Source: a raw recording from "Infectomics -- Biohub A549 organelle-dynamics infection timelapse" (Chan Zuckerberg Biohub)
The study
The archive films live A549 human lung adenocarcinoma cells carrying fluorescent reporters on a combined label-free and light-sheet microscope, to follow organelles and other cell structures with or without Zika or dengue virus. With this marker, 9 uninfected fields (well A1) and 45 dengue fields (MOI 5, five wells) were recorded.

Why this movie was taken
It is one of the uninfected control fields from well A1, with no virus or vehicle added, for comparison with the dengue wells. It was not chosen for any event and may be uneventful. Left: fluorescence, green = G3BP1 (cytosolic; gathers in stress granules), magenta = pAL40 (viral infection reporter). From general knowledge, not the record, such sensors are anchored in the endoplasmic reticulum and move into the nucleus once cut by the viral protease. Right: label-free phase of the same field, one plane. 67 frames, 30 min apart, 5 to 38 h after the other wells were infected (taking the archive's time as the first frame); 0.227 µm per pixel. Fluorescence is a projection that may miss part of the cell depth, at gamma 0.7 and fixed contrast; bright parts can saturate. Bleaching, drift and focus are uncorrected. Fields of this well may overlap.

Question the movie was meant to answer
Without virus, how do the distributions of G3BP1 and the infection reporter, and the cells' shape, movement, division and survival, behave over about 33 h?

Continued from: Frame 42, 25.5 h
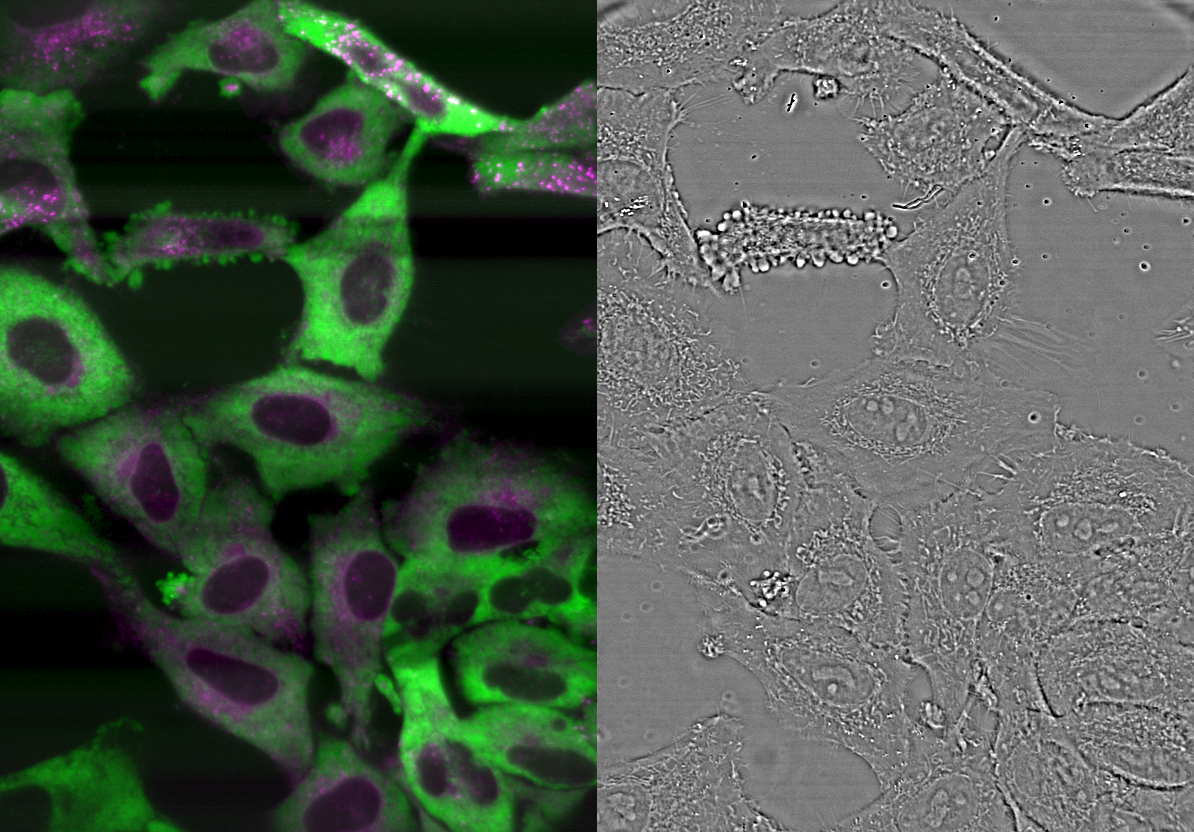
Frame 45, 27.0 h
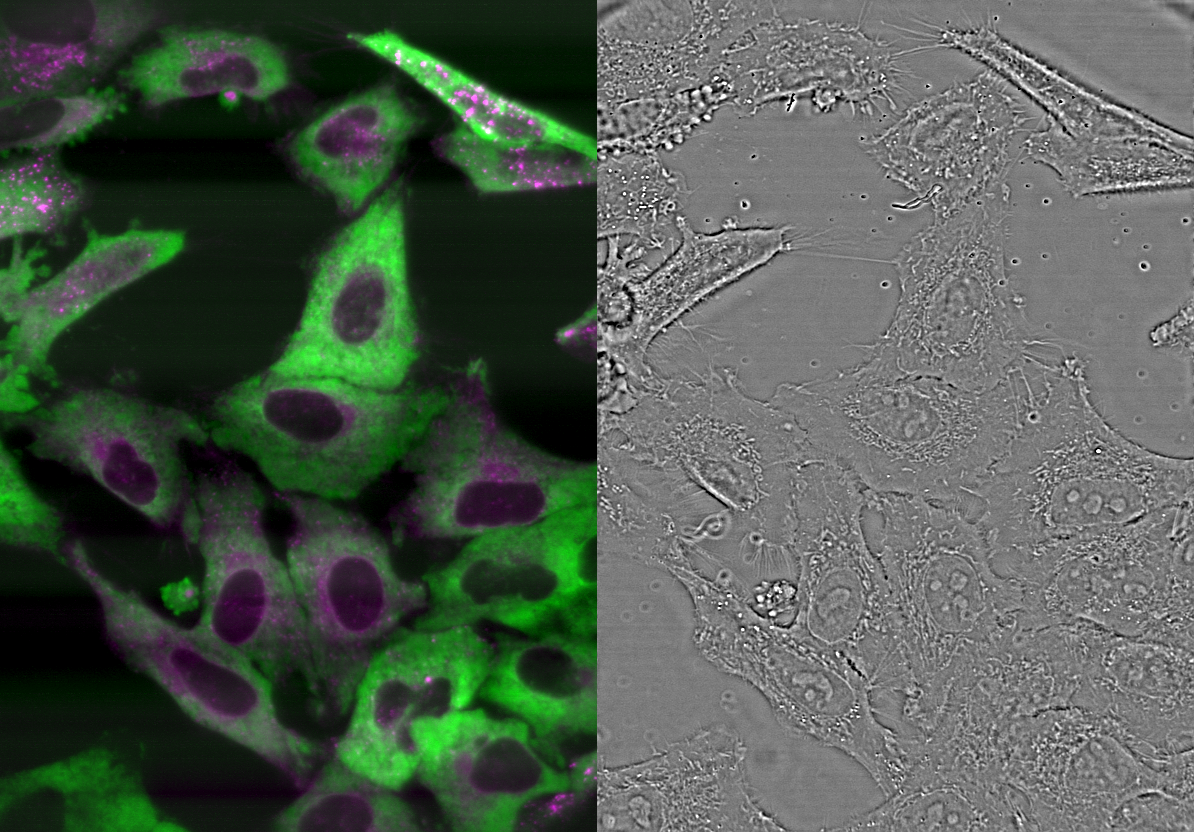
The large, flat cell at the left edge enters mitosis, and its rounding frees ground that a neighbour then takes. It is still spread with a distinct nucleus at 26.0 h, but by 26.5 h it is a sphere with G3BP1 throughout except for a faint, irregular central zone, probably chromosomes. By 27.0 h two blebbed patches lie at that edge, suggesting cytokinesis, though the frame cuts off any daughters.

The long-blebbing cell broadens toward the rounded cell at 26.5 h, then releases the upper central cell, leaving retraction fibres across the gap. It loses most blebs as it swings, again showing that blebbing is reversible and survivable.

The upper central cell's neck to the pAL40-rich cell breaks by 26.0 h, and its lower end spreads until it seals the slit against the flat cell below. The cleft in the central group also narrows to an apposed border, so that separation was temporary. G3BP1 forms no clear stress granules, and pAL40 fills no interphase nucleus.

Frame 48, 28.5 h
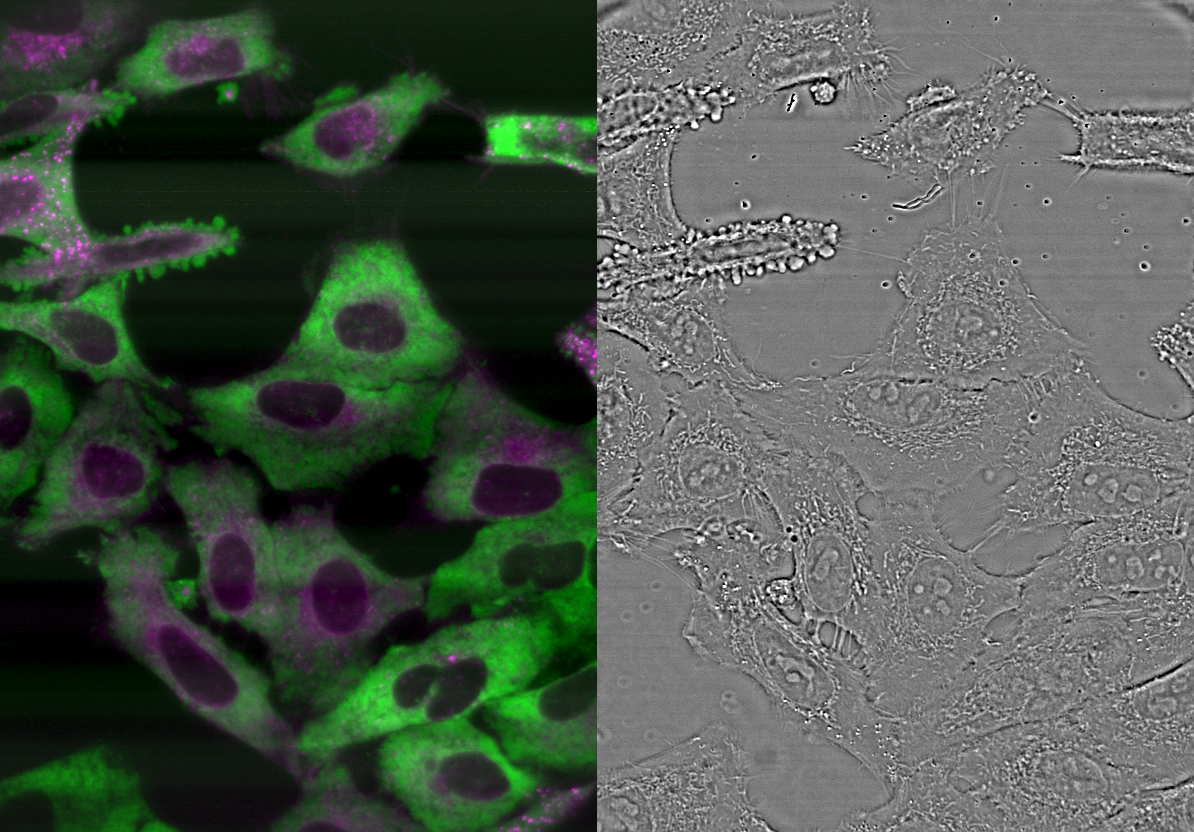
The division at the left edge is now confirmed. By 27.5 h two daughters have G3BP1-excluding nuclei, and by 28.5 h both are flattened. The upper daughter first respreads with a ragged, fingered margin, then sends a thin process toward the flat central cell. Its edge becomes a smooth arc, probably held taut between adhesions.

The upper central cell releases its top contact quickly. Its apex narrows to a bleb-tipped point at 27.5 h and is gone by 28.0 h, leaving retraction fibres, while the body broadens and the nucleus turns crosswise. Its border with the flat cell below splits open and then largely closes, so the seal reported at 27.0 h was a yielding contact. The cell above withdraws a blebbed leftward process and re-polarises toward the pAL40-rich cell, whose long tip has shortened to a blunt end.

The long-blebbing cell resumes blebbing by 27.5 h, barely advancing. G3BP1 forms no clear stress granules, and pAL40 does not clearly fill nuclei.

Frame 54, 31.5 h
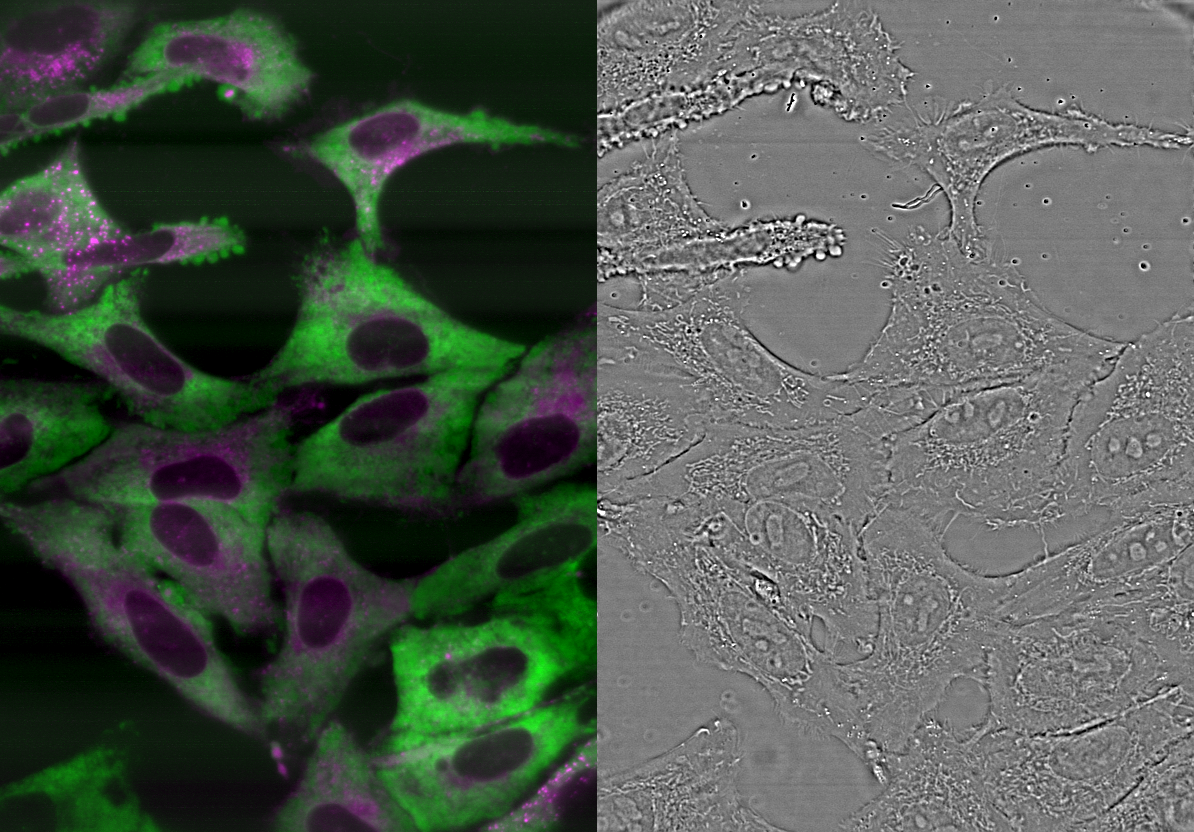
The upper central cell explores by repeated protrusion and withdrawal. It sends a narrow arm up to the cell above by 29.5 h, curls a ruffled sheet from its left side at 30.0 h, then drops the arm by 30.5 h, probably as weak adhesions let go. The cell above next stretches rightward and down, its arms held as taut arcs, and they touch again by 31.5 h. As it flattens, the pAL40 that overlay its nucleus lies beside it, supporting superposition rather than nuclear entry.

The flat cell below withdraws its left end, reopening the slit. To its left, a neighbour slides rightward, its nucleus turning crosswise, and takes some of the vacated ground.

The bright cell at the lower right pulls in its long left tail by 30.5 h, and its nuclear lobes draw together. A pAL40 spot stays near the cleft, as a centrosome-associated organelle might.

The long-blebbing cell barely advances. No clear stress granules form, nor does any division appear.

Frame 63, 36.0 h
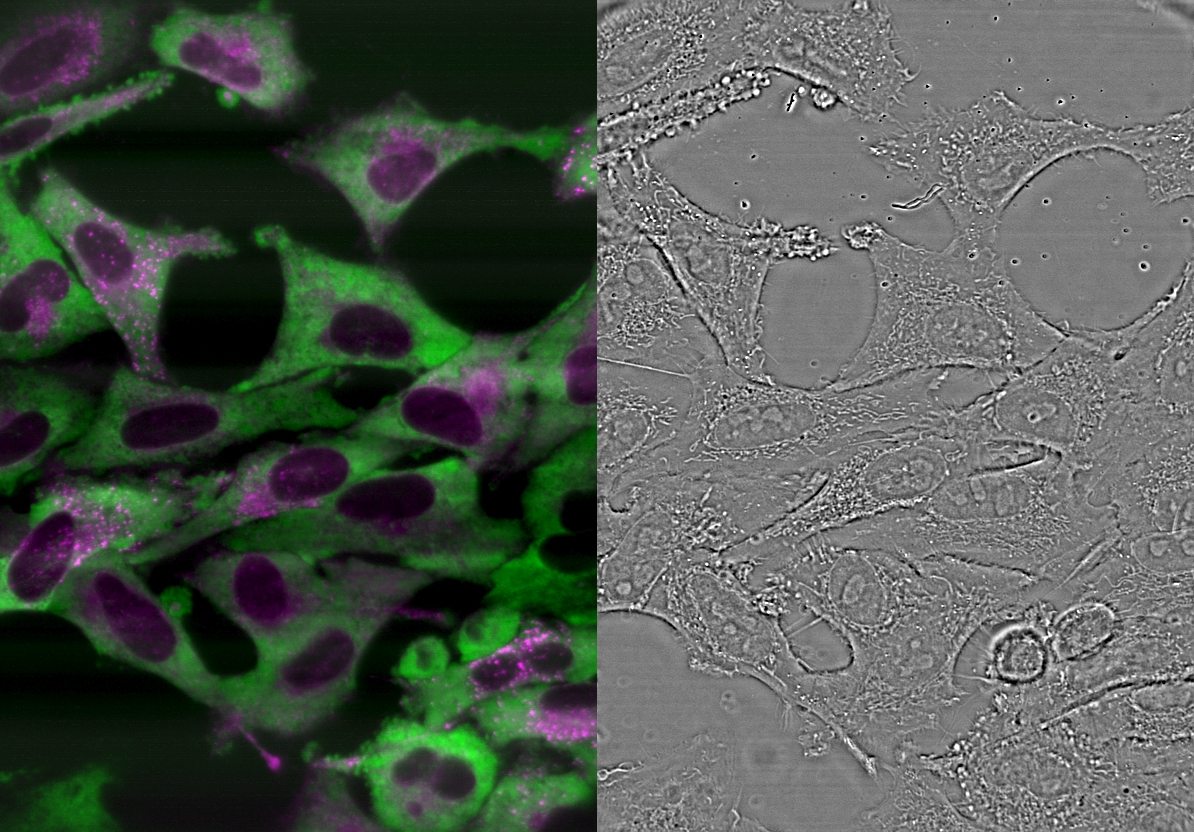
The clearest turnover is at the lower right, where the bright cell with the lobed nucleus divides. It rounds its outline at 34.0 h with both nuclear lobes intact, then respreads and thins by 35.0 h as a pAL40-rich cell presses in. At 35.5 h it has contracted into a smooth oval, its nucleus gone and G3BP1 throughout except for a narrow bar, almost certainly the metaphase plate. By 36.0 h two small, phase-bright spheres lie there as daughters. A lobed nucleus therefore did not stop this cell from entering mitosis and separating. The bright cell just below is a separate neighbour whose own nucleus becomes lobed.

In the central group, a cell migrates rightward across its flat neighbour. Their nuclei overlap at 34.5–35.0 h, then separate, while its juxtanuclear pAL40 haze travels with its nucleus. Contact here does not block movement. A second cell with juxtanuclear pAL40 follows, and behind it a pAL40-punctate cell enters from the left.

The long-blebbing cell is intact at 35.0 h, but by 35.5 h its body and nucleus can no longer be made out and only a blebbed tip remains, joined to a flat pAL40-punctate neighbour. It may have withdrawn past the edge or flattened; its fate is unclear.

G3BP1 forms no clear stress granules; pAL40 spots over nuclei remain punctate, without filling them.

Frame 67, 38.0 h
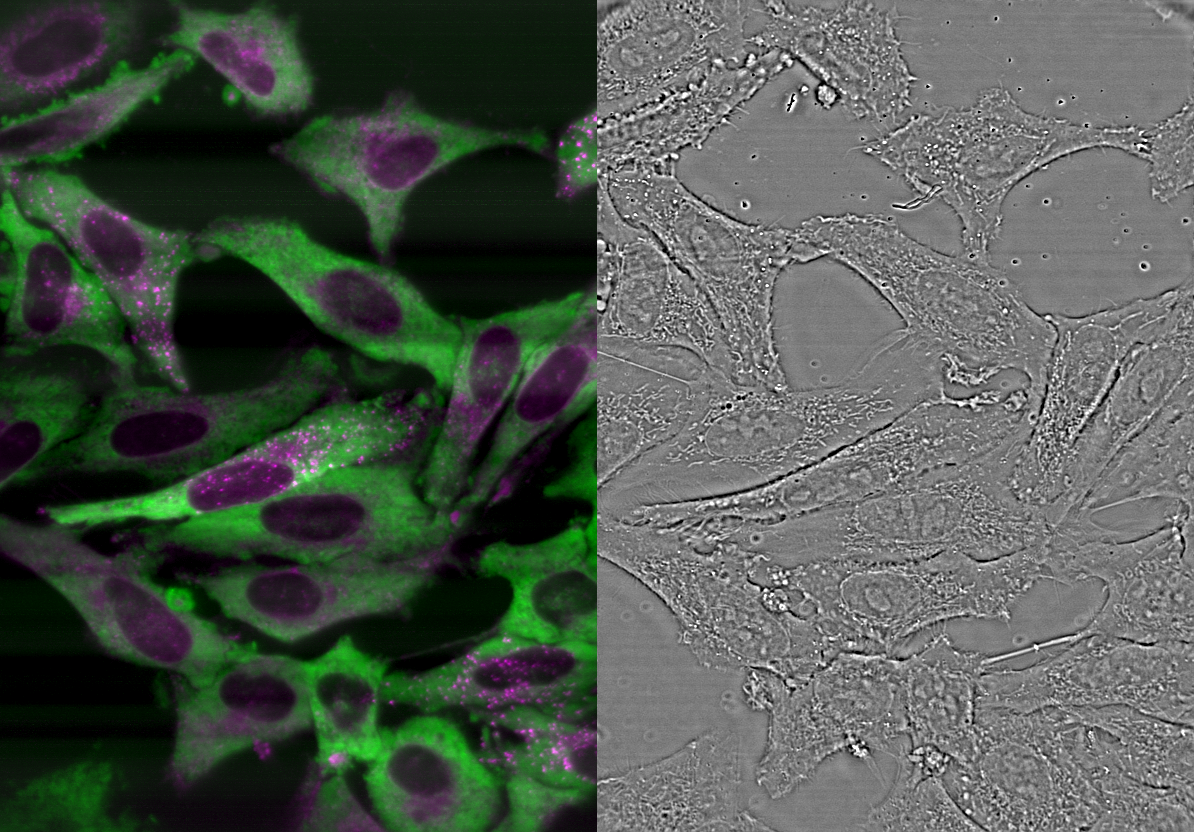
The two daughters are entering interphase. By 36.5 h both have respread with G3BP1-excluding nuclei, and they then move apart, one wedging beside a flat neighbour. That daughter's nucleus stays deeply indented, with a G3BP1-containing central spot at 38.0 h, perhaps from uneven nuclear reassembly or a cytoplasmic pocket. In the separate bright cell below, the nuclear lobes smooth toward an oval without division, so that lobing is reversible.

In the central group, the first migrating cell has already turned upright by 36.5 h. The second cell with juxtanuclear pAL40 follows across the flat neighbour and turns alongside it by 37.5 h. The pAL40-punctate cell advances into the ground they free, its nucleus following the broad front and a thin tail trailing, as in adhesion-based crawling. Above, the blebbed tip left on the flat, pAL40-punctate cell meets its neighbour at 36.5 h, and the two cells then share a taut arc as the blebs subside.

Another blebbed cell persists intact at the upper left; the earlier long-blebbing cell is not seen again. At this last time point, G3BP1 forms no clear stress granules and pAL40 remains punctate without filling nuclei, so division, migration and blebbing here trigger neither reporter response.

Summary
These A549 cells kept dividing, moving and reshaping for 33 h without a visible response in either reporter. G3BP1 stayed diffuse in the cytosol and out of interphase nuclei, as expected when mRNA is not being condensed into stress granules. It entered the nuclear space only at mitosis, when envelope breakdown mixes the compartments, and was excluded again in respreading daughters.

Divisions recurred: two neighbouring cells at 7.0–8.0 h, two more by 10.0–10.5 h, then others near 20, 21–22, 23–23.5, 26.5–27.5 and 35.5–36 h, with a further mitotic rounding at the lower edge at 11.5 h. Cells rounded on retraction fibres, and daughters often blebbed and then flattened, usually within one to two hours.

Between divisions, cells crawled, exchanged contacts and opened and closed gaps, probably as adhesion and actomyosin tension shifted. A few upper cells instead blebbed for hours and stayed intact. Several nuclei became lobed (15.0 h), and some smoothed again (19.0 h, 38.0 h); one cell with a lobed nucleus reached metaphase at 35.5 h. pAL40 formed puncta or a juxtanuclear haze, with a faint rim around nuclei that fits ER-membrane anchoring.

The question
The movie answers it clearly for this field, but only partly for uninfected cells in general, since it is one of nine fields from one well. G3BP1 formed no clear stress granules, and pAL40 filled no clearly visible interphase nucleus (compare 5.0, 20.5 and 38.0 h): inside segmented nuclei it was typically about 0.6 of the level in the surrounding cytoplasm. These absences are meaningful, because in two dengue fields of the same experiment pAL40 rose several-fold above the cytoplasm in most measured nuclei from about 14 h, and in the one inspected by eye G3BP1 also gathered in bright granules. Puncta over nuclei, as at 24.0 and 38.0 h, are better explained by projection.

Cells divided (7.0–8.0, 10.0–10.5, 19.0–20.0, 23.0–23.5, 26.5–27.5, 35.5–36.0 h), migrated throughout, and none clearly died. One long-blebbing cell was lost from view after 35.0 h, and a small G3BP1-containing body in the central group is of unknown origin. Edge traffic prevents a survival or division rate. G3BP1 brightness fell by about a third over the movie, as it did in another control field, so bleaching is likely and brightness comparisons are limited.

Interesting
1. Long-lived, reversible blebbing. Neighbours under the same conditions differed: one cell blebbed, with short smooth pauses, until at least 35.0 h, while another smoothed and migrated away by 22.0 h. This could reflect high contractility or weak membrane–cortex attachment. I am confident of the switching, not its cause. Test with myosin II or ROCK inhibition, adhesion and ezrin imaging, and a caspase reporter.

2. Reversible nuclear lobing. A nucleus that looked like two bodies at 15.0 h was one heart shape by 19.0 h, without division. Lobed nuclei were also common in another control field, so they belong to this culture's baseline and should not be read as a virus effect. Cytoskeletal force or organelle indentation is plausible; lobed daughters might instead reflect faulty reassembly. I am fairly sure of reversibility in the central cell. Test with 3D imaging of lamin, chromatin and centrosome markers, with microtubule or actomyosin perturbation.

3. Fading pAL40 puncta. Detected puncta fell from about 640 at 5.0 h to about 180 at 20.0 h, partly recovering to about 290 by 38.0 h as a punctate cell moved in. Another control field fell from about 600 to 310 by 20.0 h, so this is not peculiar to this field. Bleaching, lysosomal turnover, falling expression or cell exchange could explain it; confidence in the cause is low. Test with ER and lysosome markers, lineage tracking and reduced-exposure controls.

